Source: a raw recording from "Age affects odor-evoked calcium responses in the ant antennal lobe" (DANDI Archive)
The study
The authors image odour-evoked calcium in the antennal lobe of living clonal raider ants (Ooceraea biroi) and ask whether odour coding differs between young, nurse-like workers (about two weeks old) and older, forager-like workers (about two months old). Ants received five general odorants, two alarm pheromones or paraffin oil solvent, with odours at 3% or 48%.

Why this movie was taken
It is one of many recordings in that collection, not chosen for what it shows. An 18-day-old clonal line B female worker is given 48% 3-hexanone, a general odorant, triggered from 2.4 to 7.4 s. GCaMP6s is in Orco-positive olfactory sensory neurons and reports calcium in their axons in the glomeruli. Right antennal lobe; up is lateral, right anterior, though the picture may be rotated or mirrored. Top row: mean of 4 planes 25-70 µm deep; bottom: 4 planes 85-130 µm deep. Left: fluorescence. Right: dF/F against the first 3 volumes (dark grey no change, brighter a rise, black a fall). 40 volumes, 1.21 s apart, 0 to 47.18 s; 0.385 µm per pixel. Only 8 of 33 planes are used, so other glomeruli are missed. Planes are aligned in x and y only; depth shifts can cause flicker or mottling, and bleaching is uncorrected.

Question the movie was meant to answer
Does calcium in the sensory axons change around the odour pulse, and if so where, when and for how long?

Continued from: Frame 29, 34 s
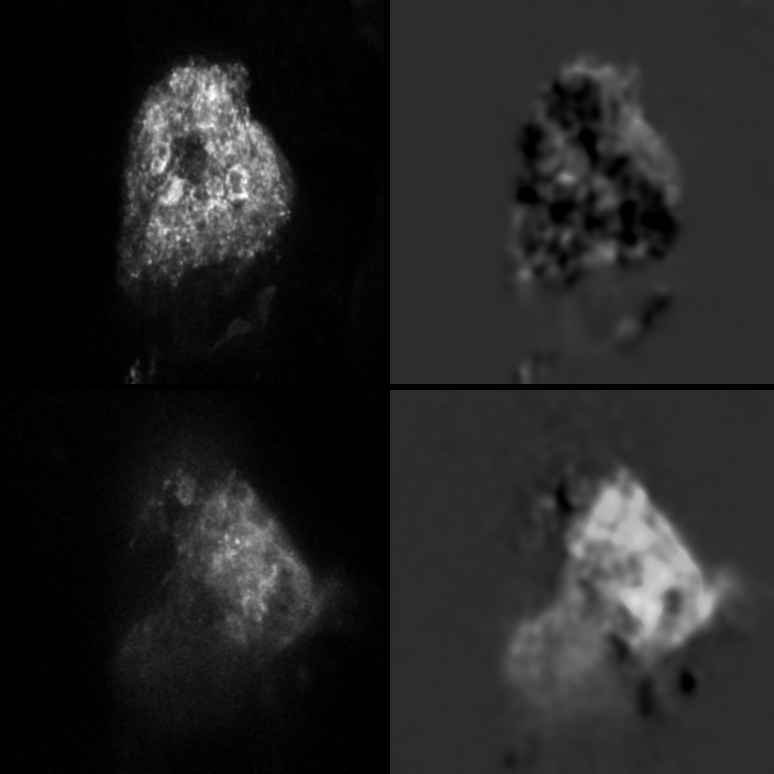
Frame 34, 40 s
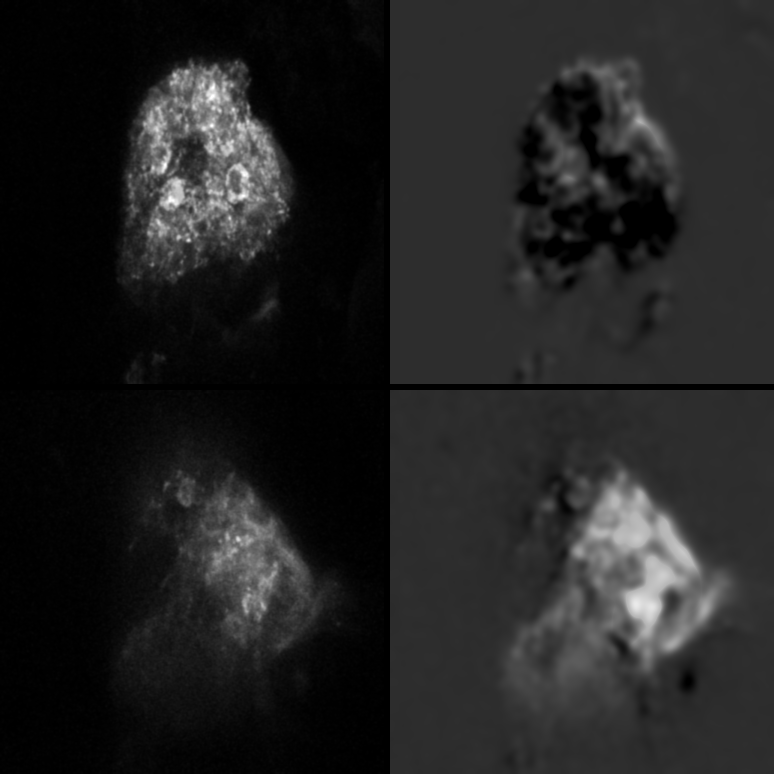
Calcium in the deep sensory axons seems to have levelled off or to be falling only slowly, about 32 s after the odour valve closed. The middle of the second group stays strongest in every volume, still more than two thirds above its pre-odour level, so those axons are the best candidates for a lasting 3-hexanone response, through residual odour or slow receptor recovery. The apex holds at about a third above, and the diffuse lobe fades a little more.

Small movements continue and limit this reading. At 36 s the deep lobe's lower border and glomerular rings sharpen and brighten, then largely revert. Narrow raised strands along the deep flank match fluorescent fibres or tissue edges, so they are probably not newly recruited glomeruli. Shallow axons at the border opposite the apex drop at 38 s, partly recover at 39 s and drop again at 40 s, too erratic for inhibition.

The shallow lobe now shows nearly the same cross-section as the quiet volume at 3.6 s. Against that volume the deep rise remains, so the mixed baseline alone does not create it, and bleaching would only hide part of it.

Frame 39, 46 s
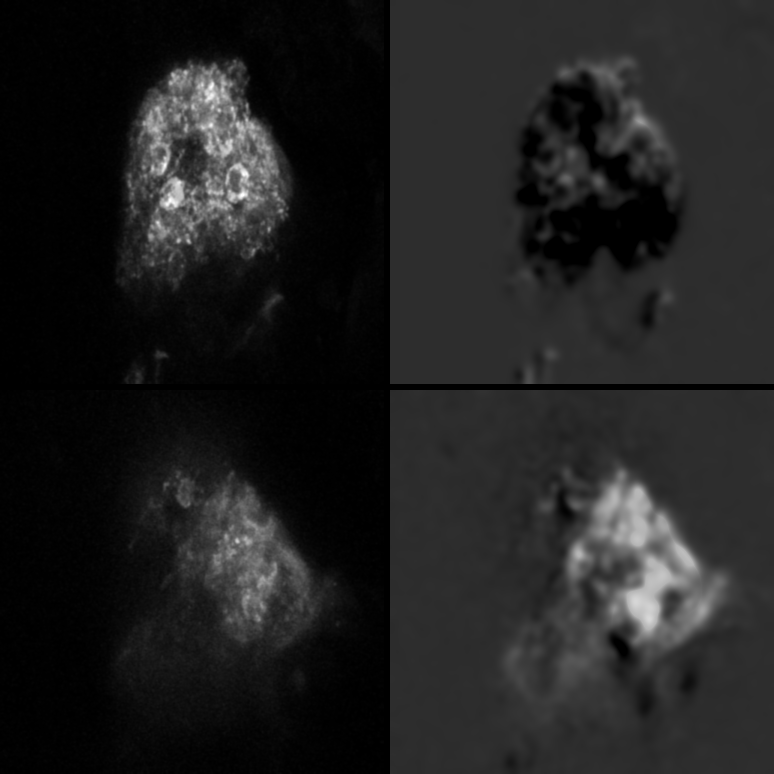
Calcium in the deep sensory axons has not visibly returned to baseline about 39 s after the odour valve closed. Near the apex and in the middle of the second group it has hardly changed since 40 s, at about a third and about 70 to 80% above the pre-odour level, so the plateau continues; only the diffuse lobe and the tissue between the two groups keep fading. Such persistence far exceeds GCaMP6s's usual decay, so lingering 3-hexanone or slow receptor recovery probably keeps some input going, or calcium is cleared slowly. Depth drift could add a little.

The gap below the second group widens at 42 s, narrows, then widens again at 46 s, which fits small tissue movements rather than axons switching off and on. In the shallow lobe, falls merge along the border opposite the apex as fluorescence there recedes and rings near the core sharpen, which is drift. The rest of the shallow lobe has dimmed fairly evenly to about a tenth below its pre-odour level, in tissue at nearly the same depth as at 3.6 s, so bleaching explains that part better than inhibition does.

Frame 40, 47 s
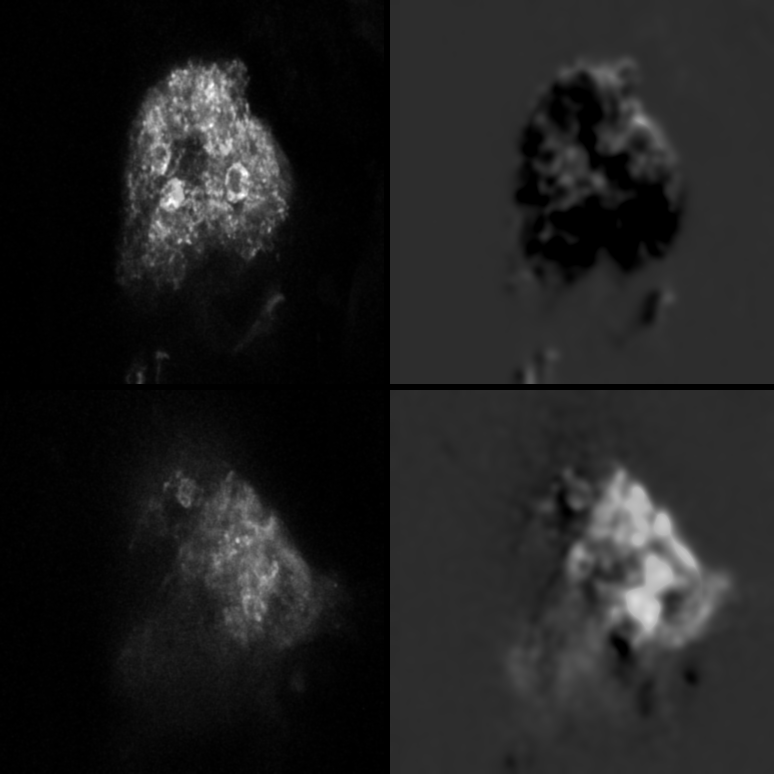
The deep sensory axons are still well above baseline as the recording ends, about 40 s after the odour valve closed, and little changes in this last step. The middle of the second group remains strongest, and the diffuse lobe fades slightly again. One spot on the deep flank below the apex brightens and rounds up while the neighbouring tissue edge and the small ring beside the apex sharpen, so a slight shift explains it better than renewed firing. The shallow axons keep the same falls from bleaching and drift.

Across the movie, the best evidence for odour-driven input is the deep rise that began at 4.8 s, before the 7 s jolt, near the apex and in the second group, with the diffuse lobe starting faintly alongside. It grew until about 13 s, held to about 16 s and then declined slowly. The shallow axons probably responded too, but more weakly and only until about 25 s. The shallow section now nearly matches the 3.6 s volume, and the deep lobe is still brighter than it was then, so part of the late rise is very probably calcium. How much of it is continuing input rather than slow clearance remains open.

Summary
Olfactory sensory neurons in the antenna detect odour through receptor-Orco channels and send spikes along axons to glomeruli, where calcium entry drives transmitter release. GCaMP6s therefore reports the antennal lobe's input. The brain moved during the three baseline volumes (0 to 2.4 s), leaving dF/F unreliable along one flank. About 2.4 s after the trigger, at 4.8 s, deep axons brightened near the apex and in a second group farther down, and a diffuse lobe began to rise faintly with them. By 6 s all three had strengthened. A jolt at 7 s blurred the response, but it was clear again at 8 s, just after the valve closed. It grew to three to four times the pre-odour fluorescence by about 13 s, held to about 16 s, then declined slowly, halving by about 25 s, probably as odour cleared and terminals removed calcium. A second jolt at 33 s briefly erased the flank, which returned at 34 s. From about 34 s the apex and second group levelled off; at 47 s they were about a third and 70% above their pre-odour level, and the diffuse lobe about a fifth. Shallow axons brightened more weakly, by about a quarter near 13 s, and were back by about 25 s. Their later falls are better explained by bleaching and drift than by inhibition.

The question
Yes, calcium in deep sensory axons very probably rises with the odour pulse: the increase begins at 4.8 s and strengthens by 6 s, after a quiet volume at 3.6 s and before the 7 s jolt. The best-supported sites are the apex and second group; the 8 s frame repeats them. Not every glomerulus was recruited: a ring beside the apex changed far less. The signal peaks at about 13 to 16 s and is still raised at 47 s, so its end was not captured. A weaker shallow response is probable, since most of the lobe rises and falls alongside the deep signal, but drift at the same time makes its map unreliable. No solvent trial was compared. A second 3-hexanone recording of this ant and recordings of two other ants also begin at 4.8 s, whereas the same ant given 48% alarm pheromone, and another ant given 3% ethylpyrazine, show no such lobe-wide rise. Airflow alone is therefore an unlikely cause.

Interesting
First, the deep signal grew for nearly 6 s after the valve closed and outlasted usual GCaMP6s decay. Lingering odour, slow receptor recovery or slow calcium clearance could explain this. I am fairly sure of the growth, which the other 3-hexanone recordings share, and moderately sure of the late persistence, which differs between them. Odour measurement at the antenna, antennal recordings and solvent trials with motion-corrected volumes would test it.

Second, the diffuse lobe lacks clear glomerular rings and never levelled off as the apex and second group did. It ended at about 8% of its peak rise, against 15% and 19%. It could contain axons from receptors that recover faster, or carry scattered light from neighbouring tissue. The difference is modest and its cause uncertain. Full-depth imaging, a neuropil stain and lower concentrations could separate these.

Third, some glomeruli look like bright shells around dim centres, notably beside the shallow core at 24 and 47 s. Sensory terminals may concentrate in an outer layer, as in honeybees, leaving the centre to other neurites. I am moderately sure of the shells, though drift affects their visibility. Co-labelling sensory axons, projection neurons and synapses in fixed brains would test this.

